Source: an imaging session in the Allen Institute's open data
# Two shifts of inhibition: parvalbumin cells in the visual cortex of a mouse drifting in and out of drowsiness

This mouse was shown moving dots to probe how its visual cortex handles motion. It spent much of the hour sitting still, with its pupil shrinking and at times its eyelids drooping. Its parvalbumin (PV) interneurons, the main source of fast inhibition in cortex, did not wind down with it. They changed shifts. About half of them were most active when the animal stirred. Another quarter became active as it settled, and at the low points of arousal these cells surged for about five seconds at a time, in four visual areas at once. In them a surge was several times the size of the response to a second of dots.

## The cells and the experiment

Most PV interneurons are basket cells, which collect excitation from many nearby pyramidal neurons and return inhibition to their cell bodies. A minority are chandelier cells, which contact the start of the axon. PV cells are often treated as one pool that tracks local excitation and keeps it in check.

The session comes from the Allen Institute's OpenScope programme. A five-month-old male mouse, whose PV cells made the calcium indicator GCaMP6s, sat head-fixed on a wheel with no task. A two-photon microscope followed 67 PV cell bodies for 63 minutes: 17 in primary visual cortex (V1), 19 in the anterolateral area (AL), 10 in the anteromedial area (AM) and 21 in the posteromedial area (PM). Each area was imaged at two depths in layer 2/3, near 170 and 260 µm. Activity is given as the percentage rise in fluorescence above a cell's baseline (% ΔF/F), and changes in it as points on that scale. The signal follows firing over seconds and does not resolve spikes. The V1 cells were dim, so their amplitudes are not directly comparable with the others.

For 50 minutes the mouse saw 1,989 one-second displays of dots, half a second apart. The dots filled the screen, a small patch, or both with different directions. Full-screen dots moved forward (towards the nose, assuming the usual screen layout), backward or upward, but never downward. Successive blocks varied their coherence (the share of dots moving together), density, speed and patch size. A response here is the rise during a display. It starts from calcium left by the previous display, so it tends to understate the visual drive. Twelve minutes of sparse flashed spots ended the session.

The wheel turned faster than 1 cm/s for only 16% of the time, mostly in short bouts. Pupil width, the usual outward sign of arousal, ranged about threefold. Between minutes 19 and 26 the eye was often half closed. No electrical brain activity was recorded, so "drowsy" is an inference from the eye and the wheel.

## Arousal hands activity from one set of cells to another

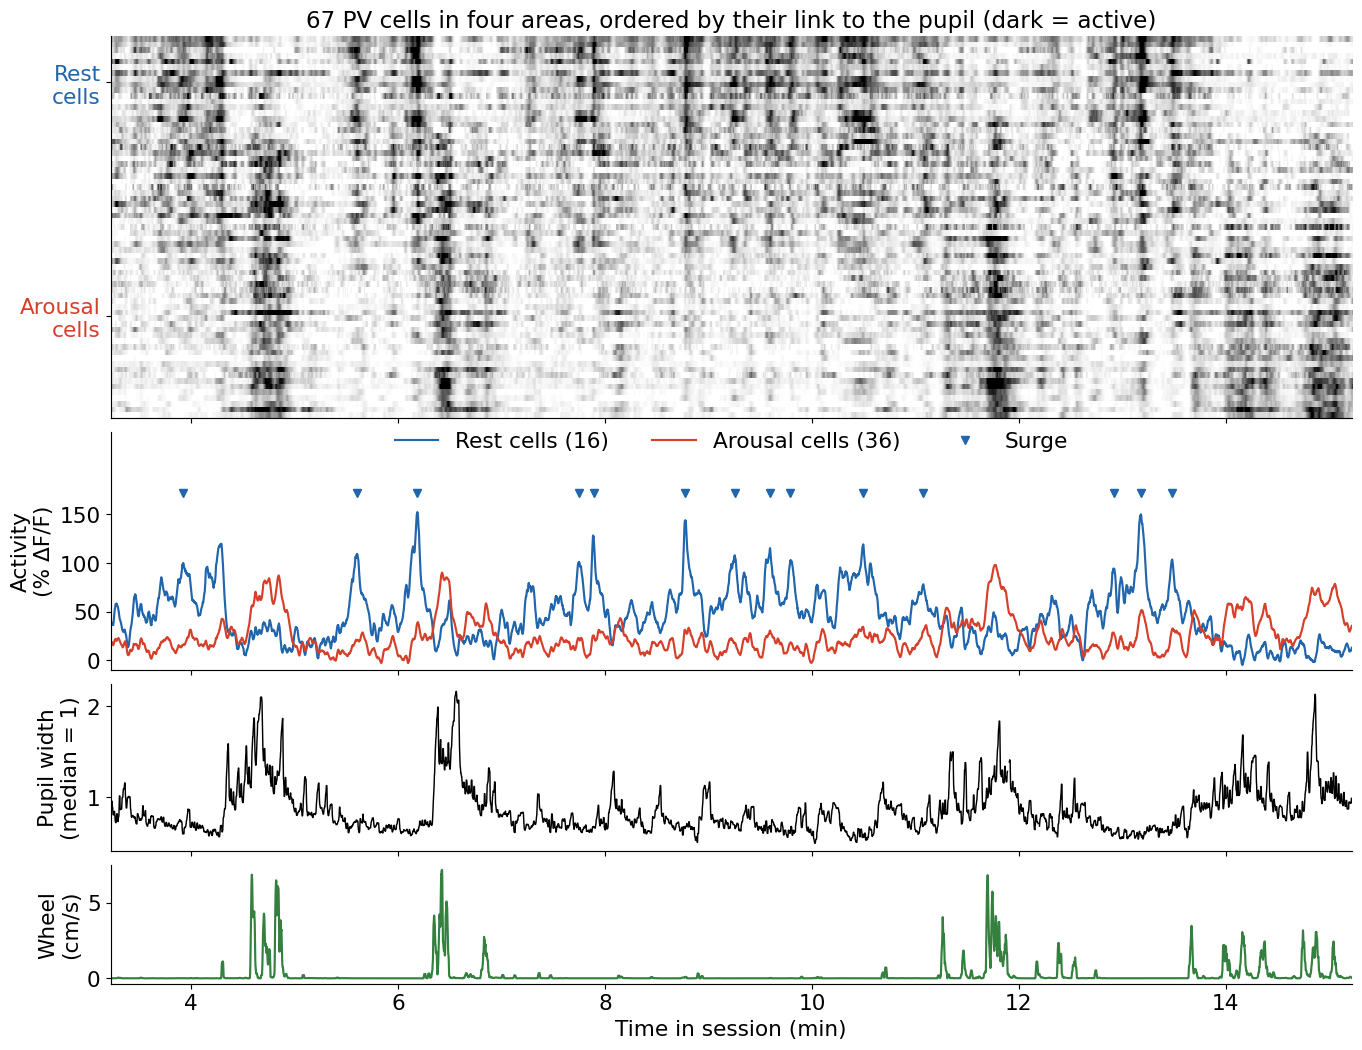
The twelve minutes above show the alternation. While the dots were running, 36 of the 67 cells rose and fell with the pupil (median correlation +0.42) and 16 did the opposite (−0.41). I call them arousal cells and rest cells. The other 15 had no reliable lean. The names mark the two ends of a range, and the data do not establish a gap between them.

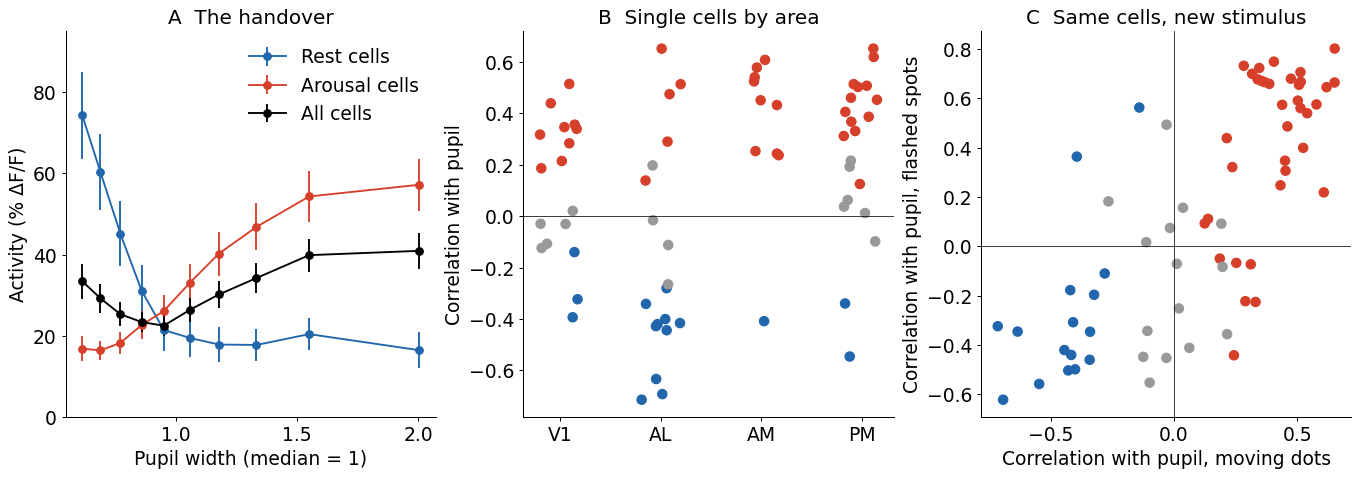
From the narrowest tenth of pupil widths to the widest, rest cells fell from 74% to 16% ΔF/F, while arousal cells climbed from 17% to 57% (panel A). The two curves bend in different places. Rest cells did nearly all their changing below the median pupil width, and arousal cells did most of theirs above it. The whole population was therefore least active in the middle: 33% with the narrowest pupil, 23% near the median and 41% with the widest.

The two arms of this U follow different things. Arousal cells largely follow movement. All 36 rose when the wheel started to turn, by a median of 27 points, and during stillness their link to the pupil shrank to +0.14. Rest cells responded inconsistently to the start of movement, with a median change of 1 point. They were less active during movement than during stillness (28% against 44%), but they covered their whole range with the wheel still, when their link to the pupil strengthened to −0.55. They seem to track how deeply the animal has settled.

Most cells kept their lean. Across cells, the pupil correlations from the first and second halves of the dot period agreed at 0.84. Under the flashed spots, 44 of the 52 cells kept their sign (panel C). The pattern survived the removal of slow drift, of the pupil's response to screen brightness and of the periods of drooping eyelids. It was also present both with and without subtraction of the neuropil, the glow of fine processes around each cell.

Other work offers a mechanism. Locomotion activates many PV cells in V1, even in darkness (Pakan et al., 2016), while others fall quieter (Dipoppa et al., 2018). Bugeon et al. (2022) found that putative basket cells were most active when a stationary mouse's cortex fell into synchronized oscillation, whereas putative chandelier cells preferred running. Stimulating the basal forebrain, the source of cortical acetylcholine, can either activate or suppress PV cells (Alitto and Dan, 2013). Differences in subtype and in response to such modulators may underlie the split. The basket and chandelier division is unlikely to be the whole answer, because arousal cells were the majority here and chandelier cells are scarce.

## Rest cells surge at the low point of arousal

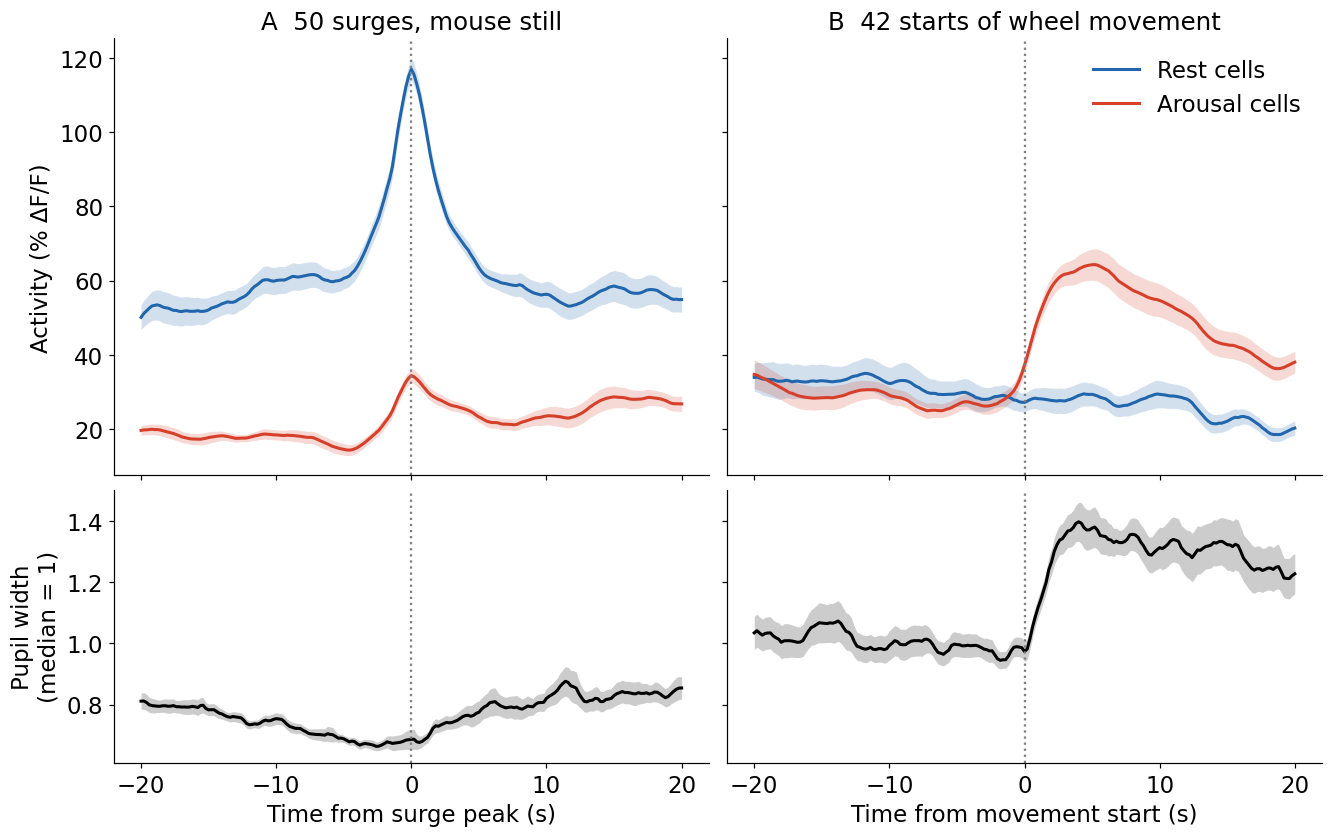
On top of their raised background, the rest cells swelled and ebbed together. Of 61 large peaks in their joint activity, 50 came with the wheel still, and I call these surges (panel A). They are the tallest crests of a continuous fluctuation, with no clear boundary from the smaller ones. A surge lasted a median of 4.9 seconds at half its height, with the middle half between 3.8 and 5.9 seconds. Surges came irregularly, typically about half a minute apart. The typical rest cell gained 51 points, against 6 for full-screen dots, although this sets its largest five-second peaks against an average one-second response.

Surges marked a turning point. Of 29 surges during the dots with a measurable pupil, 26 fell in the narrowest fifth of pupil widths. The pupil typically narrowed by 8% over the ten seconds before a surge and widened by 13% over the following 6 to 12 seconds. After other still moments with a similar starting pupil it widened by only 2%. Rest cells are defined by their link to the pupil, so part of this is expected. The flashed spots give an independent test, and there too the pupil widened by about 14% after a surge, against 2% otherwise. Surges did not herald running. The wheel turned within 15 seconds after 16% of them, compared with 23% of still moments in general.

A surge spanned all four areas. When surges were picked out from AL's rest cells only, the six rest cells in the other three areas rose with them on 52 of 57 occasions. The neuropil brightened in all eight imaging planes. Most other PV cells joined in more weakly, so that 52 cells rose reliably and only two fell, and the typical arousal cell gained about 12 points. This argues against a shift of the brain through the plane of focus, which should dim about as many cells as it brightens.

The areas also shared more of their fast activity. Fluctuations of the neuropil faster than about a second correlated between areas at 0.13 during movement, 0.29 during ordinary stillness and 0.44 during surges. Part of that last step was already present between surges when the pupil was narrow. One plausible reading is that a surge is a bout of synchronized cortical activity, which drives rest cells hard and ends as arousal begins to recover. PV activity is also known to rise over the course of slow-wave sleep (Niethard et al., 2021). Whether these bouts were waking oscillations or brief entries into sleep cannot be told from this recording.

## The two sets cut across areas

Every area contained both kinds of cell, and opposite kinds lay as little as 40 µm apart. During the flashed spots, which played no part in defining the sets, two cells of the same kind in different areas correlated at 0.33. Two cells of opposite kinds in the same imaging plane correlated at only 0.22. Location still mattered, since cells sharing both kind and plane reached 0.46 and cells sharing neither kind nor area managed 0.07. Distant arousal cells were bound together largely by movement. With movement excluded they correlated at only 0.17, below the 0.24 of unlike neighbours, whereas distant rest cells stayed at 0.34. Widely shared inputs explain this more simply than direct connections between distant cells of a kind.

The mixture was uneven. Rest cells made up 10 of 19 cells in AL, but only 3 of 17 in V1, 2 of 21 in PM and 1 of 10 in AM. The other nine AM cells were all arousal cells. Two of V1's three rest cells reversed their lean under the flashed spots. The two depths did not differ reliably. It is tempting to conclude that arousal lowers PV inhibition in AL while raising it in the medial areas. Each area was sampled at one site in one mouse, however, so this could be a property of those small patches.

## Vision adds a smaller, widely shared signal

Full-screen dots excited 58 of the 67 cells, by a median of 3 points across the population. In the median cell, the identity of the current and recent displays predicted 4% of the variation in activity level from trial to trial, measured on held-out trials. Pupil and wheel predicted 26%, and they were the better predictor in 58 cells. A slow indicator favours slow influences, however. For the rise within a single display, the stimulus was the better predictor in 43 cells, though both did poorly (5% against 3%).

Activity was dense. On a sparseness scale where 0 means equal activity for all 153 dot conditions and 1 means activity for only one, the median cell scored 0.30. A single cell's large calcium events came about 1.4 times a minute and lasted several seconds, far longer than any display.

Suppression was uncommon. No cell was reliably pushed below its starting level late in a full-screen display, although a few had dipped below it just after the dots vanished. Three cells responded more to the small patch than to the whole screen, as expected from a suppressive surround, while 51 preferred the whole screen. Enlarging the patch raised the response of 43 cells and lowered that of one. Only a few cells registered a patch moving differently from its background. Receptive fields were not mapped, and the patch may have missed most of them.

Rest cells kept their visual signal when they went off shift. Between the narrowest and widest thirds of pupil width, their background fell from 56% to 16% ΔF/F. Yet their extra response to the full screen over the small patch averaged about 13 points in both states. In arousal cells the same measure was smaller, 3 to 6 points, with no secure change. Arousal thus seems to withdraw a separate, non-visual drive from rest cells and leave their visual input working.

## Horizontal motion beats upward motion, and the preference lasts

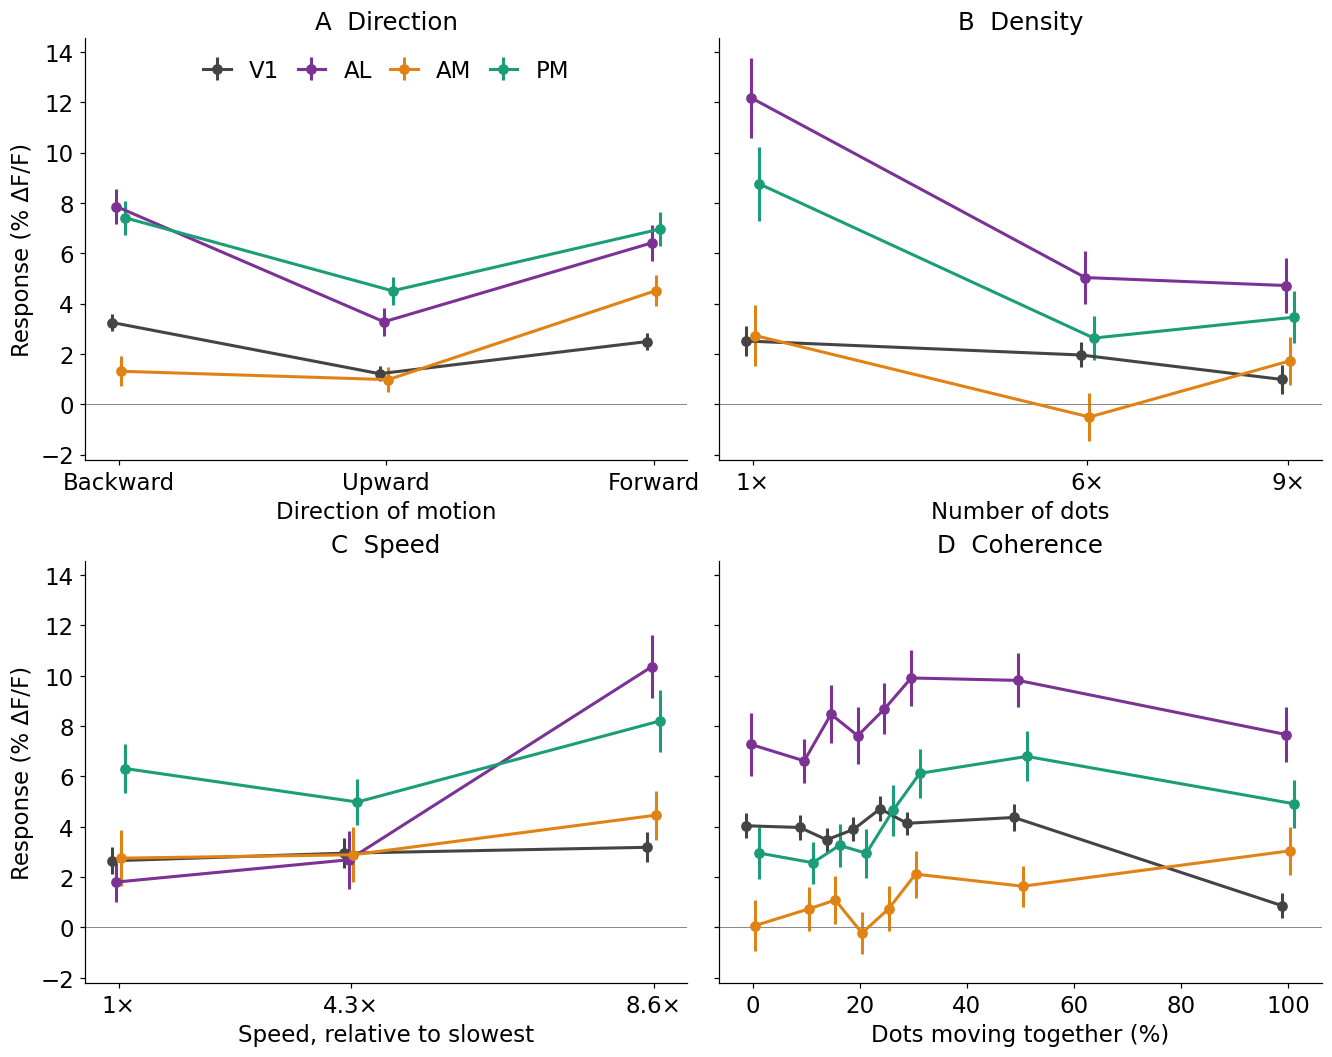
The three directions of fully coherent motion drew different responses from 41 cells. Of these, 20 responded most to backward motion, 18 to forward and only 3 to upward. The two horizontal directions were often close, and only 20 cells reliably told them apart. The population responded about twice as strongly to either (5.6 and 5.3 points) as to upward motion (2.8; panel A shows each area). Rest cells and arousal cells were tuned about equally often, 11 of 16 and 21 of 36.

Of 18 cells already clearly tuned in the first half of these trials, 15 kept the same best direction in the second half, although the pupil was by then about a third wider. That matches the agreement between randomly chosen halves of the trials, so there was no sign that preferences drifted.

The eye followed the dots, about 2.5 times farther for forward than for backward motion. After allowing for eye movement, pupil and wheel, about 30 cells remained tuned. AM was the one area with a strong one-way bias, giving 4.5 points to forward motion and 1.3 to backward, and its forward response grew with arousal. This result is less secure. Forward motion also made the mouse stir slightly more, AM cells were closely tied to movement, and on still trials the forward response halved, though the bias remained.

The horizontal preference may be inherited. Neurons across mouse visual cortex show a slight bias towards horizontal dot motion (Sit and Goard, 2020), and a cell that pools many of them would keep their shared bias while averaging away their differences. The pooling is not wholly indiscriminate: PV cells are most strongly connected with pyramidal cells that share their selectivity (Znamenskiy et al., 2024). That could let neighbouring PV cells prefer opposite directions.

## Fewer dots drive PV cells harder

If PV cells simply reported the amount of stimulation, more dots should drive them harder. The opposite happened (panel B). The sparsest display evoked 7.2 points on average, while displays with six and nine times as many dots evoked 2.7 and 2.9. The response fell with density in 22 cells, 18 of them in AL and PM, and rose in three. The effect held when the mouse was still and whether its pupil was wide or narrow.

Speed mattered most in AL (panel C). Its cells gave about 2 points to the slowest dots and 10.4 to dots moving 8.6 times faster. Ten of its 19 cells preferred faster motion and one slower, whereas PM split about evenly. AL's pyramidal neurons are known to favour fast, coarse patterns and PM's slow, fine ones (Han et al., 2022). The PV cells of AL fitted that description, but those of PM showed no overall preference for slow motion.

One guess for the density effect is that isolated dots sweep through a receptive field as large, distinct changes in brightness, whereas crowded dots blur into a texture and engage more surround suppression upstream. Denser displays were also brighter and narrowed the pupil more. Allowing for the pupil left 16 cells with the effect, but density and brightness cannot be fully separated here.

## Perfect coherence weakens the response in V1

Coherent motion was not needed to drive these cells (panel D). The population gave 4.0 points to wholly incoherent dots, 6.3 at half coherence and 4.4 at full coherence. V1 behaved most unexpectedly. Its response stayed near 4.1 points from zero to half coherence, then dropped to 0.9 when every dot moved together. The drop was reliable in 12 of its 17 cells, and it appeared for all three directions and in both halves of the block. Its size is less certain, because the same fully coherent display drew 2 to 3 points from V1 in later blocks. Ten of the 19 AL cells dropped too, and three rose. AM seemed to go the other way, gaining about 3 points, but that rise could not be separated from changes in the eye, pupil and wheel, and the same display evoked nothing there in the density block.

Pooling could explain the drop. A noisy display contains many directions and excites pyramidal cells of every preference, all of which feed the local PV cells. A perfectly coherent one excites only a subset. This is a guess, since no pyramidal cells were recorded. The eye's pursuit of coherent dots is a less likely cause, because V1's drop remained after allowing for it.

## What this session adds

In this mouse, PV cells carried a modest visual signal on top of a much larger, slower signal about the animal's state, and the state signal had opposite signs in neighbouring cells. Their average hides much of this, spanning 18 points across pupil widths while the two sets change by 58 and 40 points in opposite directions. If the sets contact different pyramidal cells, or different parts of them, then settling into drowsiness changes where inhibition lands as well as how much there is. Testing that would take identified subtypes, an electrical record of the surges, and more than one animal.

